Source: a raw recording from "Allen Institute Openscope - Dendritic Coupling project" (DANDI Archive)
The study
Awake head-fixed mice, free to run on a wheel, view Gabor-patch sequences and natural movies, first habitual and in later sessions with violated patterns. The project asks whether coupling between apical dendrites and cell bodies depends on how well visual input matches predictions.

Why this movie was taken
It is one recording of many, not chosen for its content. Female mouse 655042 (Cux2-CreERT2;Camk2a-tTA;Ai93, 98 days), lateromedial visual area (LM); GCaMP6f in layer 2/3 pyramidal neurons brightens when calcium rises with activity. Two-photon planes recorded simultaneously: left, nominal 50 µm, aimed at apical dendrites (may include upper somata); right, 150 µm, aimed at cell bodies. Bright cells can ghost at the same spot in the other panel. Clip 0 to 50.27 s, 160 frames, about 0.32 s each (3 raw frames averaged, so single Gabor images are barely resolved). Blank screen 0 to 9.9 s, then regular Gabor sequences ('rotate' block: four 0.3 s images plus 0.3 s blank, every 1.5 s), no violations. Running speed (2.5 s means): 10 to 19 cm/s to 22.5 s, 0 to 6 at 22.5 to 30 s, then 8 to 26. Motion-corrected and denoised by the authors; fixed contrast per panel, much wider range on the right, so brightness is not comparable; gamma 0.7. Scale and orientation unknown.

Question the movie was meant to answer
How does calcium activity at the two depths vary over time, and does it relate across depths, to the visual stimulus or to running?

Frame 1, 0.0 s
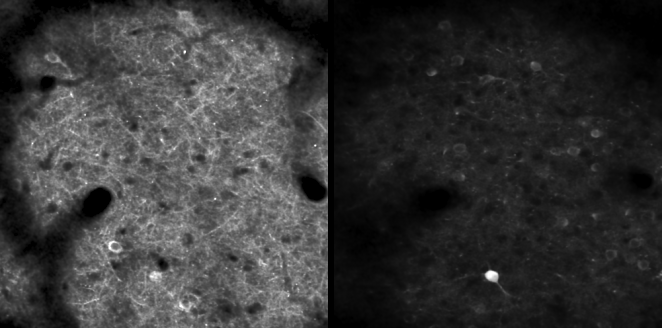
Layer 2/3 pyramidal neurons of the higher visual area LM are being sampled at two depths. Their cell bodies combine visual input with signals from other areas, and their apical tufts rise toward layer 1, where much feedback arrives. Spikes and dendritic events let calcium in; GCaMP6f brightens within tens to hundreds of milliseconds, then fades. The experiment asks whether tuft and soma activity stay coupled when visual input is predictable; this clip covers only a blank screen and then regular Gabor sequences.

The shallow plane is a dense felt of fine labelled processes, probably apical dendrites mixed with axons, broken by unlabelled vessels and small dark gaps that may be unlabelled cells. A few ring-shaped somata show that this plane also reaches the top of layer 2. In the deeper plane, scattered somata form dim rings because GCaMP is largely kept out of the nucleus, as expected of healthy cells.

The mouse is running before a blank screen, and most deep somata are dim, suggesting low calcium. One soma is intensely bright, nucleus apparently included, with a process attached: strong activity or indicator overload could explain it. The bright patch at its matching shallow position may be its ghost. A single frame shows brightness, not yet activity.

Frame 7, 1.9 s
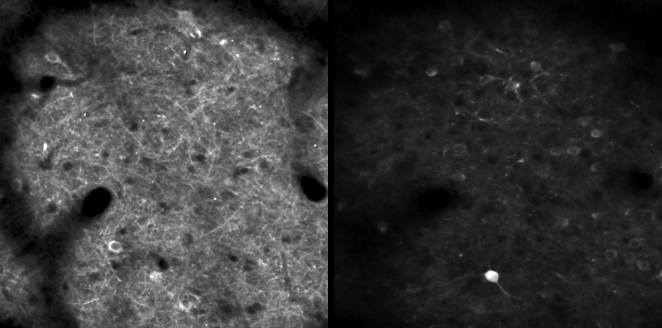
With nothing on the screen and the mouse running, several neurons become active together at about 1.6 to 1.9 s. The clearest is one deep neuron, in which calcium rises together along many branches radiating from a small bright centre. Because the branches brighten within about one frame, spikes backpropagating into the dendrites are a likely cause, though a dendritic event could contribute. The centre is smaller than the neighbouring ring-shaped somata, so this is probably a cell cut off-centre, or its trunk, with the soma just outside the plane.

It is not alone. Several faint soma-sized patches at the margins of the deep plane brighten in the same step, and another ring-shaped soma begins to rise. In the shallow plane, short segments and spots also light up between about 1.3 and 1.9 s, some near the vessel-lined edge, while the surrounding felt stays steady. These are probably dendrite pieces or boutons of individual cells. The shared timing suggests a brief, loosely synchronous event in a sparse set of neurons. No bright counterpart sits above the active deep arbor, so the two depths cannot yet be linked. This activity cannot be a Gabor response, and steady running alone does not explain its timing.

The intensely bright soma does not visibly change, but its core is at the display limit, so small changes could be hidden.

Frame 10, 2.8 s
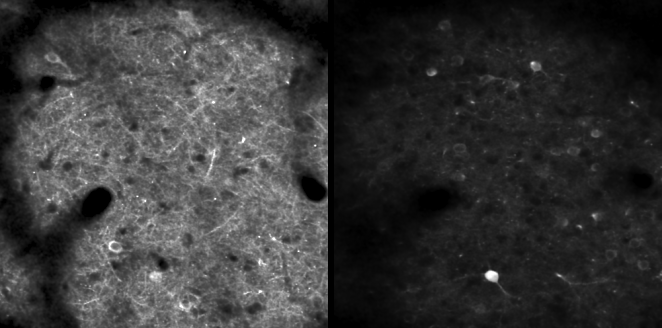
The deep neuron that fired near 1.6 to 1.9 s is now clearing its calcium. Its centre and most branches dim together over the next 0.6 to 0.9 s, consistent with pumps and buffers removing calcium after a brief event, plus GCaMP6f's own decay.

Other neurons take over. One ring-shaped soma brightens from 2.2 s. Another, beside the fading arbor, jumps at 2.8 s while that arbor is dim, so it is probably a separate cell. A thin process elsewhere in the deep plane also lights up at 2.8 s.

In the shallow plane, a straight segment, probably a dendrite, rises along its visible length by 2.8 s. Other short pieces brighten at about the same time, some roughly above the newly active deep process. They could belong to one neuron, but no connection is visible, and coincidence remains possible.

With the screen still blank, this staggered activity is not Gabor-driven; it is probably spontaneous, on a running background.

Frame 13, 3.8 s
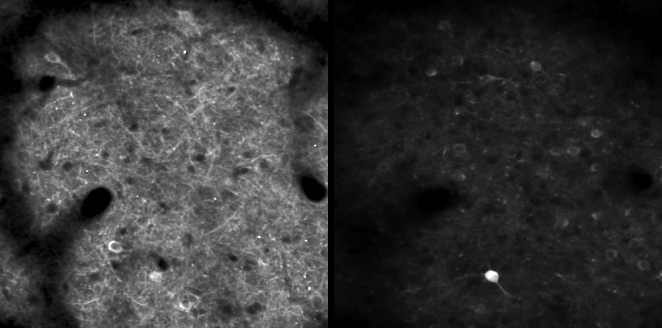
A brief cluster of spontaneous activity ends here. The straight shallow dendrite is brightest at 3.2 s, then falls almost to the surrounding felt by 3.5 s. Thin dendrites have a lot of membrane for their volume, so pumps probably clear calcium quickly once firing or local input stops.

The thin deep process and a small bright spot nearby follow the same course, peaking around 3.2 s and mostly faded by 3.5 s. The short shallow pieces roughly above that process fade with them. Their different shapes argue against simple ghosting, so one neuron spanning both depths is plausible but not shown. Because other cells quiet in the same step, the shared timing could instead reflect loosely coordinated network activity.

The soma beside the earlier arbor also dims by 3.5 s, while the soma active since 2.2 s declines more gradually. With the screen blank and the mouse still running, neither condition explains this ending.

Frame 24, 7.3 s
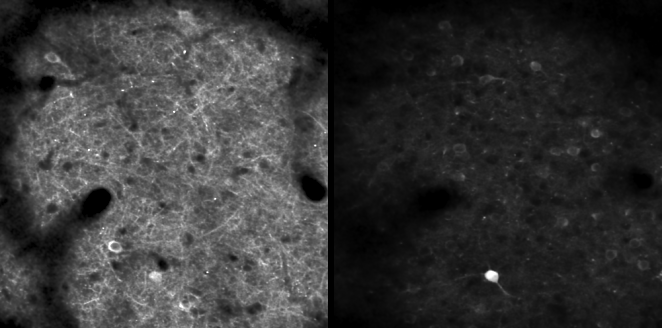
The network is in a quieter spell: most deep somata stay dim, while activity in the shallow plane is limited to a short segment and scattered points rather than whole branches. The segment, beside the vessel at the far side, flashes alone at about 4.7 s and is nearly gone by 5.1 s, probably a dendrite piece. A few spots beside the shallow ring-shaped soma light up by 5.7 s and persist to 7.3 s, although that soma does not visibly change. A separate cluster near the lower edge flashes around 6.0 s and is gone by 6.6 s, when more spots appear farther up, some roughly in a row. Isolated, aligned points suggest boutons along active axons, though spines or dendrites crossing the plane are possible. Cux2 neurons elsewhere in cortex are probably labelled too, so these axons could be local or long-range.

In the deep plane, one soma, probably the one active since 2.2 s, fades over several frames, while a nearby soma brightens modestly. No matching deep event accompanies the shallow activity. With the screen blank and the mouse running throughout, this turnover is probably spontaneous.

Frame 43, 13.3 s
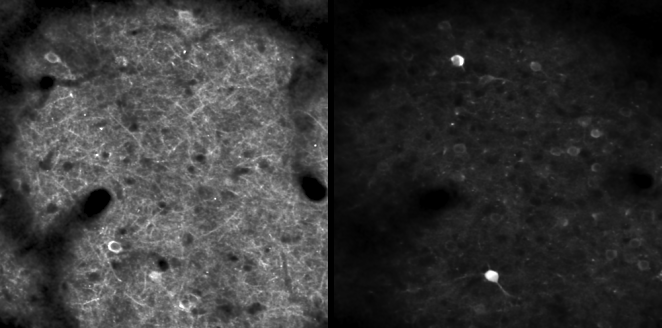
The Gabor sequences begin at 9.9 s, yet there is no broad response across the population: most deep somata stay about as dim as during the blank. One neuron is the exception. Its soma brightens briefly at 8.2 s and dims by 9.2 s. It then rises through 11.4 s to a first peak at 12.0 s, dips by 12.6 s, and surges to a much higher peak at 13.3 s, when a short process attached to it also stands out. Two bursts, the second stronger, fit this better than steady accumulation. The peaks fall about 0.6 and 0.4 s after the sequence onsets due near 11.4 and 12.9 s, so visual drive is possible, but the cell was already active during the blank.

The best candidate so far for a link between depths also appears. A small deep spot, faint until 12.3 s, lights up at 12.6 s, peaks at 13.0 s and is fading by 13.3 s, and three shallow spots near but not directly above it follow the same course. Their offset rules out simple ghosting. They could be one dendrite and its branches, or boutons of one axon. The pair peaks a frame before the soma and has no visible link to it.

The faint ring now at the soma's matching shallow position is probably its ghost, so it is not evidence of dendritic coupling.

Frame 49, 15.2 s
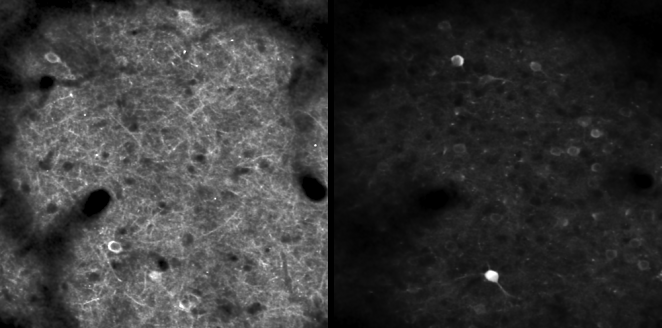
The neuron that surged at 13.3 s is now clearing calcium, then probably fires again weakly. Its soma dims steeply by 13.6 to 13.9 s and stays low to 14.5 s, so its firing probably dropped sharply. It then recovers slightly to about 15.2 s and stays well below its peak. With the rises at 12.0 and 13.3 s, this makes three successive sequences in which the cell peaked 0.4 to 0.8 s after the expected onset. Visual drive is therefore plausible, but the rises are few and unequal, and the cell was already active during the blank.

The small deep spot and its three shallow partners clear together and are close to their resting level by 13.6 to 13.9 s. They do not clearly recover with the soma, which weakens the case that they belong to the same cell. The faint shallow ring fades as the soma does, as a ghost would.

Elsewhere in the shallow plane, one isolated spot appears at 14.5 s and persists, probably an active bouton or a dendrite crossing the plane. Other deep somata stay largely unchanged despite the Gabors and running.

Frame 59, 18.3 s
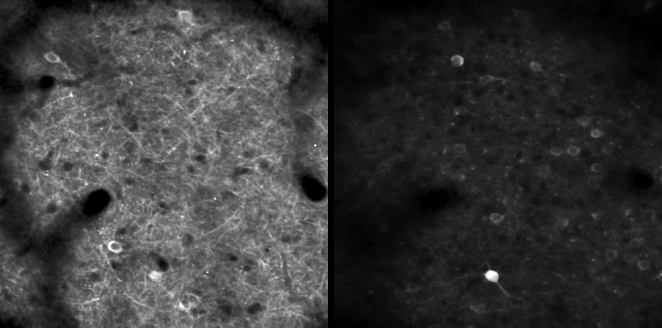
Two deep somata fire at the same moment, and then the deep spot and its shallow partners become active again. The repeatedly active soma peaks at 16.4 s, almost as brightly as at 13.3 s, dips by 17.1 s, peaks again at 17.4 s and dims by 18.3 s. A separate ring-shaped soma lower in the plane brightens in the same frame at 16.4 s, is nearly back down by 17.1 s, and is bright again at 18.3 s. Rapid re-firing before calcium has cleared would keep the first soma high between its peaks.

The deep spot flashes by 16.8 s and is faint again by 17.7 s. Its three shallow spots light up by 16.8 s, stay bright to 17.4 s and fade with it, as they did around 12.6 to 13.3 s. The repeat makes chance less likely. The deep spot could be an apical dendrite cut across on its way up, or all could be boutons of one axon, but no connection is visible. The soma peaks before and after the spot does, again favouring separate cells.

Sequences should begin near 15.9 and 17.4 s. The joint somatic peak comes about 0.5 s after the first, so shared visual input is possible. The next peaks, at the second onset itself in one cell and about 0.9 s after it in the other, do not keep that delay, and most somata stay quiet.

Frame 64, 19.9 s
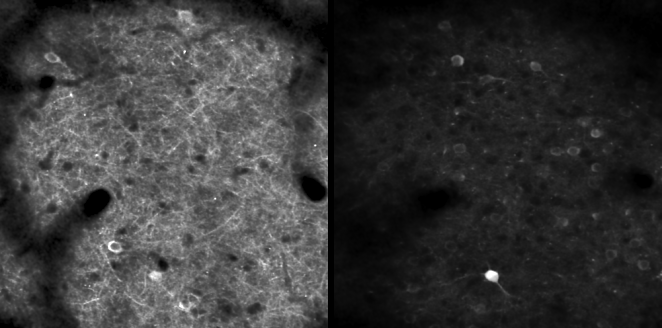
Activity is winding down at both depths, as calcium clears faster than new spikes replenish it. In the deep plane, a ring-shaped soma, probably the one that was brighter at 18.3 s, holds its level to 18.7 s, dims clearly by 19.0 s and is close to background by 19.9 s. That course fits firing that stopped near 18.7 s. The repeatedly active soma keeps fading more gradually, so the two cells are not in step.

In the shallow plane, a spot beside the ring-shaped soma peaks at 18.7 s and has faded by 19.3 s. It lies at the end of a thin curved process that does not clearly brighten with it, and the soma stays steady. This is probably a bouton, or a local dendritic signal.

A sequence should begin near 18.9 s, yet no deep soma visibly rises in the following second. With running continuing, this again argues against a strong population response to either, although weak or inhibitory effects remain possible.

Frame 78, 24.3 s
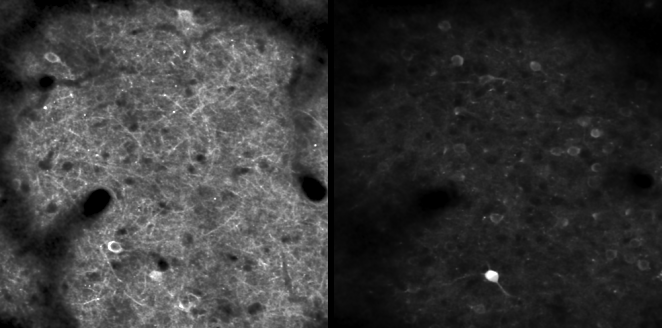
Activity passes from one deep neuron to another as the mouse slows. The soma that was bright at 19.9 s, probably the repeatedly active one, brightens to a peak around 21.8 s, so it has fired again. It then dims clearly by 22.8 s and further by 23.7 s, as clearance outpaces new calcium entry. A different ring-shaped soma brightens by 23.4 s and is brighter still at 24.3 s. A bright spot beside it appears at about the same time, perhaps its own neurite.

Running drops at about 22.5 s, close to the first soma's decline, but that cell also faded during steady running and most others do not change. One slowing cannot show a link. Sequences should begin near 20.4, 21.9 and 23.4 s, and the two somata again do not respond together.

A short deep process flashes at 20.6 s and weakly again at 24.3 s. The small deep spot and its shallow partners brighten weakly together at 20.9 s, a third coincidence after 13.0 and 16.8 s, which strengthens the case for one neuron or axon. Elsewhere in the shallow plane, aligned spots light up from 22.8 s at several of the same places as near 7 s. Their repeat as a group favours boutons along one axon, with no clear deep partner.

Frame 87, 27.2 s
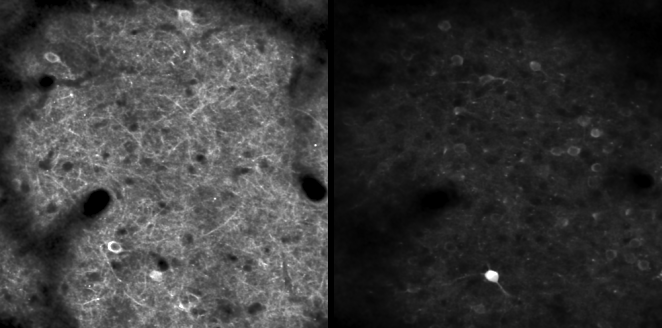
Activity winds down at both depths while the mouse is slow or still. In the deep plane, the ring-shaped soma that brightened by 24.3 s is already dimmer at 24.7 s, falls further by 25.3 s, and by 27.2 s is barely visible. The repeatedly active soma also eases slightly, while the soma beside the earlier arbor keeps its resting level. Firing has probably dropped in the first two and calcium is being cleared. Many of the aligned shallow spots also fade by 25.3 to 25.9 s, which would fit loosely shared network quieting, but nothing shows that they belong to the same cells.

The spot at the end of the thin curved process beside the shallow ring-shaped soma is active again, bright at 24.7 to 25.3 s and faded by 25.9 s. Both the soma and the process stay steady, so this repeat again favours a bouton or local dendritic signal over spikes of that soma.

Sequences should begin near 24.9 and 26.4 s, yet no deep soma clearly rises. Low running may contribute to the quiet, but similar lulls occurred during running. The background instead creeps up by about 1% at both depths; a drift so uniform is probably not firing. Blood-volume changes can shift the apparent brightness of even activity-independent GFP by about this much (PMC12119086).

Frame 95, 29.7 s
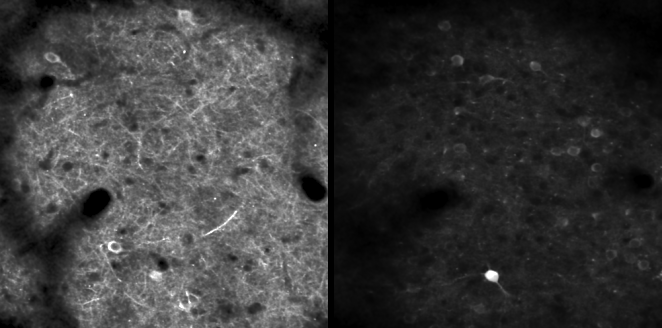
The quiet spell ends with dendritic activity in the shallow plane. A smooth curved segment, faint until 28.8 s, brightens by 29.4 s and surges along its visible length by 29.7 s. A thin vertical process, a beaded piece near the shallow ring-shaped soma and a fragment at the lower edge also stand out by 29.7 s. Such near-simultaneous brightening could come from spikes backpropagating through one neuron's tuft, or from several neurons driven together; local dendritic events remain possible.

In the deep plane, the repeatedly active soma fires briefly first. It rises at 28.8 s, peaks at 29.1 s and has lost most of that rise by 29.4 s, before the dendrites surge. It lies well to the side with no visible connection, so it is unlikely to be their source.

Sequences should begin near 27.9 and 29.4 s. The dendritic surge follows the second onset, but one coincidence does not show visual drive, and the soma peaks before that onset. Running is still low, so this activity does not require fast running. The repeating spot beside the shallow soma also peaks near 29.1 s and is fading by 29.4 s, while that soma stays steady.

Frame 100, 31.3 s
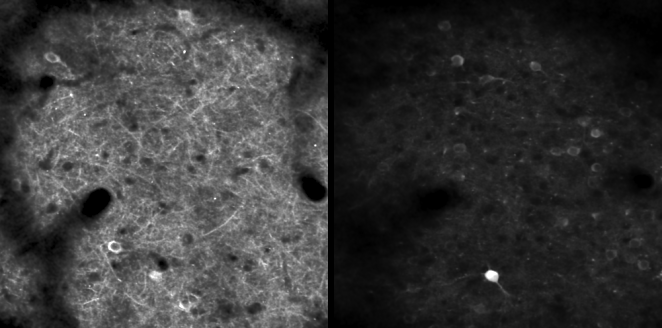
The dendritic event is brief, and calcium is cleared almost as quickly as it rose. The curved shallow dendrite drops sharply by 30.0 s and is back to a thin, faint line by about 30.4 s. The vertical process, the beaded piece and the lower fragment fall back towards the surrounding felt in the same first step. Their shared rise and fall strengthens the case for a common event, either spikes invading several branches of one neuron or a short synchronous volley in several. No visible junction decides between them. The speed suggests one spike or a short burst rather than sustained firing.

Deep somata show no matching rise and fall and stay nearly steady to 31.3 s, so no partner cell body is identified; it may lie outside the imaged plane. The shallow ring-shaped soma also stays steady.

A sequence should begin near 30.9 s and running picks up after 30 s, but neither is followed by a visible change at either depth by 31.3 s. The dendrites did not repeat their surge, though 0.4 s is too short to rule out a visual response.

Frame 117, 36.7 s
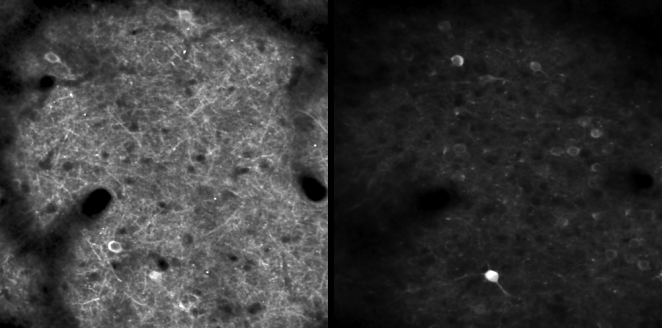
The repeatedly active deep soma fires again, probably twice, while most of the labelled population stays quiet. Its calcium jumps by 32.2 s, falls by 33.2 s and approaches its earlier level by 34.8 to 35.7 s, as would follow a short burst. By 36.7 s it has risen again, more weakly, suggesting fewer spikes.

In the shallow plane, the curved dendrite also brightens at 32.2 s, less than in its earlier surge, and fades by 33.2 s. It lies well to the side of the soma and does not join the rise at 36.7 s, so shared timing alone does not make them one neuron. The faint ring directly at the soma's shallow position at 32.2 s is probably its ghost again.

Sequences should begin near 30.9, 32.4, 33.9 and 35.4 s. Both somatic rises appear late in a sequence, but the one starting near 33.9 s evokes no clear rise, so any visual drive is unreliable. Running has resumed without broad recruitment.

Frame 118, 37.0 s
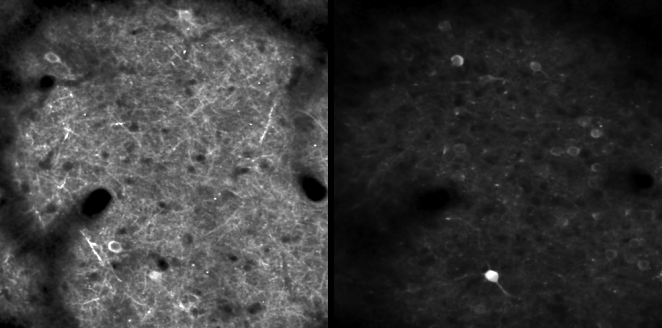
Several stretches of dendrite in the shallow plane become active together within one frame, the widest dendritic event in this plane so far. A straight dendrite beside the shallow ring-shaped soma, already faintly visible at 36.7 s, brightens along its length by 37.0 s together with a short side branch, so calcium rises on both sides of an apparent branch point. Short pieces across the nearby vessel and a straight segment far across the field light up in the same step. Backpropagating spikes could do this within one tuft, but the wide spread makes several co-active neurons more likely; shared feedback input or local dendritic spikes are also possible.

The adjacent shallow soma stays steady, so these branches probably belong to other cells. In the deep plane, a short process below the vessel also brightens, but no connection is visible, and the repeatedly active soma barely changes.

A sequence should begin near 36.9 s, too close to this frame to separate a visual response from coincidence. The mouse is running, as it was during quieter periods.

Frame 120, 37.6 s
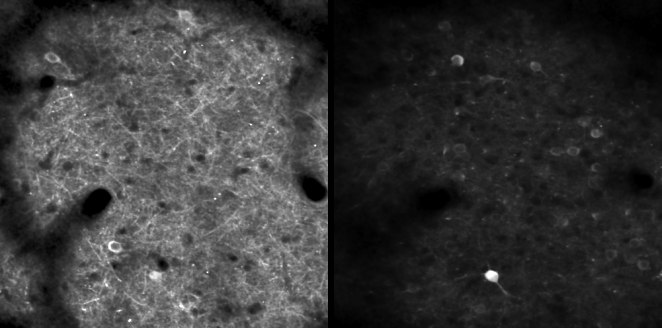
The shared dendritic event is already ending, so it was probably a spike or short burst, not sustained firing. The short shallow pieces across the vessel and the distant straight segment lose most of their signal by 37.3 s. The straight dendrite and its side branch dim together, more gradually, and are only faint by 37.6 s. A thicker branch, or one that took in more calcium, would take longer to clear. A beaded process near the upper vessel instead brightens at 37.3 s before fading, so it probably belongs to a separate cell or axon.

In the deep plane, the short process below the vessel fades with the shallow branches. This matching course modestly strengthens a possible link, though no connection is visible. The repeatedly active soma brightens briefly at 37.3 s and falls back by 37.6 s, lagging the dendritic peak, which argues against it being their source. The shallow ring-shaped soma stays steady. The decay occurs within a Gabor sequence and during running, so neither condition sustained the event.

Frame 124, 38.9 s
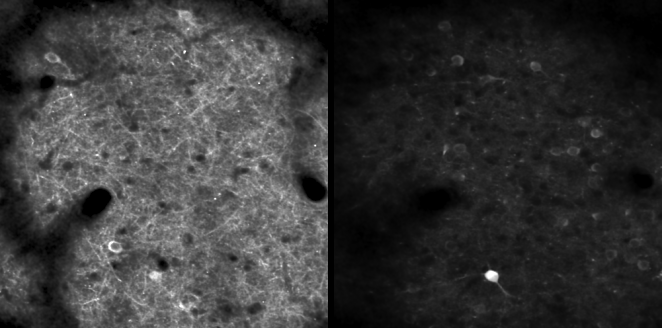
The repeatedly active deep neuron is recovering from its latest firing while a second deep neuron fires briefly. The first soma loses much of its signal by 38.3 s and is a dim ring by 38.9 s, so calcium clearance outpaces any new entry. A different ring-shaped soma beside the far vessel brightens at 38.3 s, peaks at 38.6 s and is almost back to rest by 38.9 s, together with small neurites next to it. Since this soma clears within a frame, the slower fall of the first probably reflects extra spikes rather than the size of a soma alone.

A short shallow segment on the same side, near the vessel, brightens at 38.3 to 38.6 s and mostly fades by 38.9 s, matching this second soma. It is offset, so ghosting is unlikely, and soma and segment could belong to one neuron. However, the same segment flashed near 4.7 s without a visible rise in that soma, so the link is weak. Elsewhere in the deep plane, a short process beside a dim ring-shaped soma peaks at 38.6 s and fades slightly, while its neighbour stays steady.

A sequence should begin near 38.4 s, too close to the start of the rise to separate a visual response from coincidence. The shallow ring-shaped soma remains steady.

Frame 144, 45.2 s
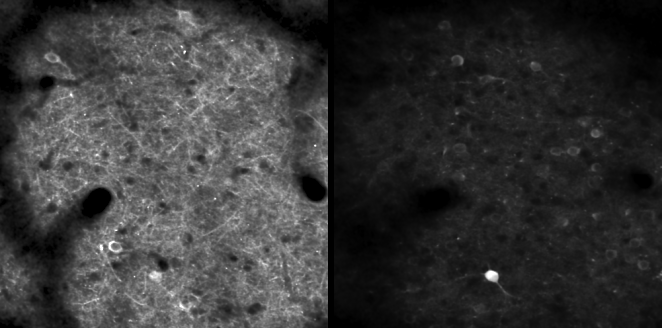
Dendrites and probable boutons in the shallow plane become active in a second widely scattered burst, and the repeatedly active deep soma fires with it. At 43.0 s, a long beaded process, a cluster beside the large vessel and several distant fragments stand out together; they are not bright at 42.0 s and have largely faded by 43.3 to 44.3 s. The soma begins to rise at 43.0 s, peaks at 43.3 s and is fading by 43.6 s. This resembles the event near 37 s, when the soma also peaked one frame after a scattered shallow burst. Shared input to several cells could explain both; a soma that lags is unlikely to drive every branch.

Before that, the same soma brightens at 39.8 to 40.2 s and is dimmer by 41.1 s. At 41.1 s a second deep spot flashes with two shallow spots near it, well away from the earlier pair. They are offset, so ghosting is unlikely, and they may be another neuron or axon crossing both depths.

By 45.2 s, spots beside the shallow ring-shaped soma below the vessel flare while that soma stays steady, favouring boutons or local dendritic signals.

A sequence should begin near 42.9 s, but onsets near 39.9 and 41.4 s bring no comparable shallow burst. Running continues, so neither explains the burst reliably.

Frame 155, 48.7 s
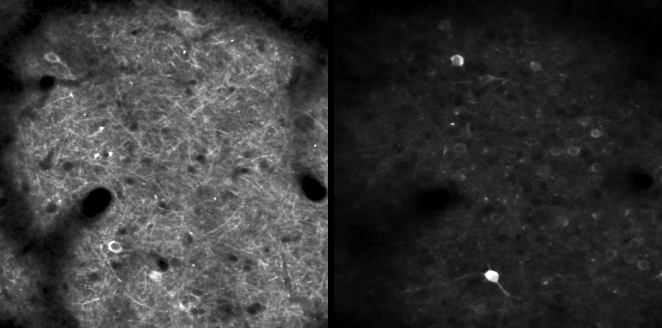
The small deep process and its three shallow spots become active together again, strongly, after about 13.0 and 16.8 s and more weakly at 20.9 s, which strengthens the case that they belong to one neuron or axon. Both stand out by 46.8 s, peak at 47.1 s, dip together near 47.8 s and peak again at 48.4 s, still raised at 48.7 s. The two peaks suggest at least two bursts of spikes. The shallow spots lie offset from the deep one and differ in shape, so ghosting is unlikely, but no connecting branch is visible.

The repeatedly active soma rises slightly at 47.8 s, settles, then brightens sharply by 48.7 s, and its short process becomes clearer. Its small rise comes as the paired spots dip and its surge as they fade, again favouring a separate cell. The intensely bright soma, steady until now, also starts to brighten at 48.7 s around its edge, as does its attached process, so it is not an inert cell. A lower ring-shaped soma flickers at 47.1 s.

The main soma's surge comes late in the sequence that should begin near 47.4 s, like those at 32.2 and 36.7 s. Many other sequences brought no such rise, so any visual drive is unreliable. Spots beside the steady shallow soma fade by 45.8 s, while most deep somata stay quiet during running.

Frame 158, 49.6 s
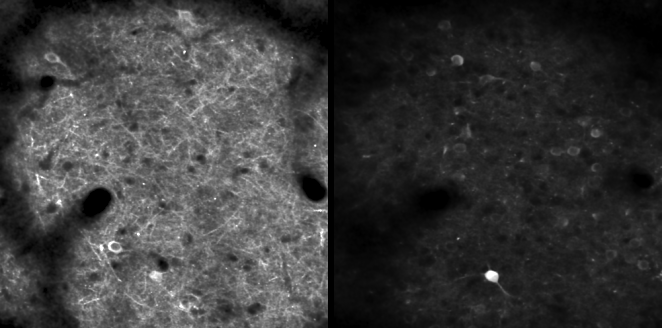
The long paired activity ends as two deep somata fire and a new set of shallow branches takes over. The small deep process loses most of its signal by 49.0 s, while its shallow partners fade in steps and are mostly gone by 49.3 s. Their traces over the clip match closely (correlation about 0.9), which fits one neuron or axon, though no link is visible. The repeatedly active soma peaks at 49.0 s, then dims through 49.6 s as firing drops. The intensely bright soma peaks in the same frame: its unclipped edge is about a fifth brighter and its attached process lights up, and both fall back by 49.3 to 49.6 s. It has probably fired a brief burst, so its steady brightness reflects a high baseline, and a clipped display, rather than a cell unable to respond. A third soma, tapering into a trunk, brightens modestly.

In the shallow plane, a branched piece near the tissue edge starts to brighten at 49.3 s and strengthens by 49.6 s, joined by other edge fragments and a segment near the far vessel. A short deep process roughly below the edge pieces lights up at 49.6 s, so a link is possible but unproven. Spots beside the steady shallow soma flare again from 49.0 s.

A sequence should begin near 48.9 s. The branches rise after it, but most earlier onsets brought no such recruitment.

